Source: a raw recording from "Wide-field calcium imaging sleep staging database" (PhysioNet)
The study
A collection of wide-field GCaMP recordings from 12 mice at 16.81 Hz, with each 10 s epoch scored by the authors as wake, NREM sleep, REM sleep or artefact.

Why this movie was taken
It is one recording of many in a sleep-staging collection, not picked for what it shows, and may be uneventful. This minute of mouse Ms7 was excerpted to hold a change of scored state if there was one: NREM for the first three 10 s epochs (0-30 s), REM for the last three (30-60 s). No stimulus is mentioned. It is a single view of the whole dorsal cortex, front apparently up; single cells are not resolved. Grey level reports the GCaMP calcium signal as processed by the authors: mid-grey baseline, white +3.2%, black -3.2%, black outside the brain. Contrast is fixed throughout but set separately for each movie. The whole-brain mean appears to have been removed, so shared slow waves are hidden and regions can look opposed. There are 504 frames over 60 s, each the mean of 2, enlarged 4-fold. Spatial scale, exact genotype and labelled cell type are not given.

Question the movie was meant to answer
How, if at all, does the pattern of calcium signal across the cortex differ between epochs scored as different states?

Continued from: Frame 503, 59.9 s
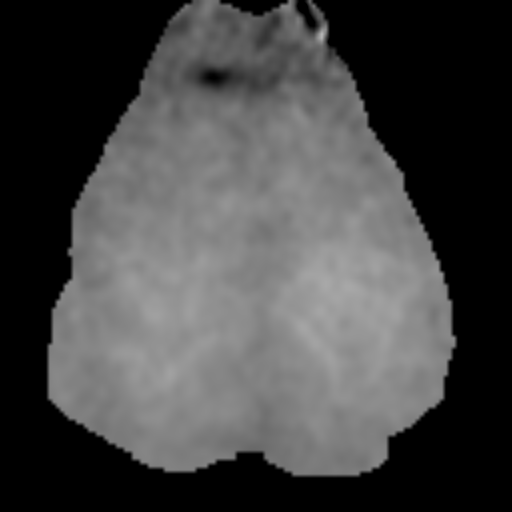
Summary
In other work, thalamocortical loops impose shared up and down states on cortex in NREM, while in REM cholinergic drive desynchronises it and blood volume rises. GCaMP reports summed calcium, but blood in overlying vessels also attenuates fluorescence (PMC13408869).

During scored NREM (0-30 s), posterior, probably visual, and parasagittal retrosplenial cortex stood about 0.3-0.5% above the mean until about 17 s. Lateral, probably somatosensory, cortex dipped on both sides at 18-20 s (-0.6%) and 23.4 s (-0.9%), as a midline streak and the veins at the olfactory bulb border brightened. An abrupt flip at 22.5-22.9 s suggests movement took part. Posterior cortex sank from about 26.5 s, before the scored switch.

During scored REM, posterior cortex stayed low (-0.45 to -0.7%) until about 40 s, and the streak returned at 39-41 s. Lateral parietal cortex then rose on both sides from about 41.2 s, peaked near 0.6% at 49.9 s, declined in steps to nothing at 57.5 s, and rose again to 0.5% at 59.9 s.

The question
This movie answers the question partly. The midline was brighter than parietal cortex throughout NREM, clearest at 23.4 s; after about 42 s of the recording, in REM, bilateral parietal signal usually exceeded the midline and frontal cortex, clearest at 49.9 s. The change did not fall at 30 s: the posterior decline began earlier and the parietal rise about 12 s later. Posterior and retrosplenial cortex rose from their early-REM low, but only to the mean or slightly above, so the occipital activation reported for mouse REM (PMC9653484) is not evident. Other recordings of this mouse argue against a state signature: a bilateral posterior-parietal rise with a dark midline occurs in scored NREM (Ms7_fc10, 20-30 s), and a bright midline occurs in REM (Ms7_fc7). Another mouse (Ms6_fc3) does show a clear posterior rise in REM, so the imaging can reveal one. Parietal signal here ran opposite to the border veins in both states (r about -0.8 in NREM, -0.9 in REM), so a neural cause is not demonstrated.

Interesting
1. Parietal cortex rose on both sides in REM (41.2-57 s and 58.2-59.9 s), in two slow episodes. I am fairly sure of the pattern, but not of its neural origin, because the border veins mirror it and vessel lines appear inside it. Balancing the front end explains only about 0.1% of it. Uncorrected fluorescence, reflectance and calcium-independent fluorescence, recorded with EMG, would test it.

2. The border veins and sagittal sinus sometimes changed together (22.9-23.6 s) and sometimes separately (26-28 s), with reversals in under half a second. A vascular location is likely; the cause is uncertain. Such speed favours brain movement over filling, and venules elsewhere showed no sleep-state changes (PMC9941497). Image registration, a labelled-plasma angiogram and respiration recording could separate them.

3. One hemisphere's posterolateral edge brightened near 11, 18, 28.6 (1.2%) and 44.8 s, with vessel-like oblique lines at the larger swings. It recurs in both states, so it does not herald REM. It could be local auditory or temporal activity, or a vessel or tilt effect; my confidence in neural activity is low. Local electrodes would test it.

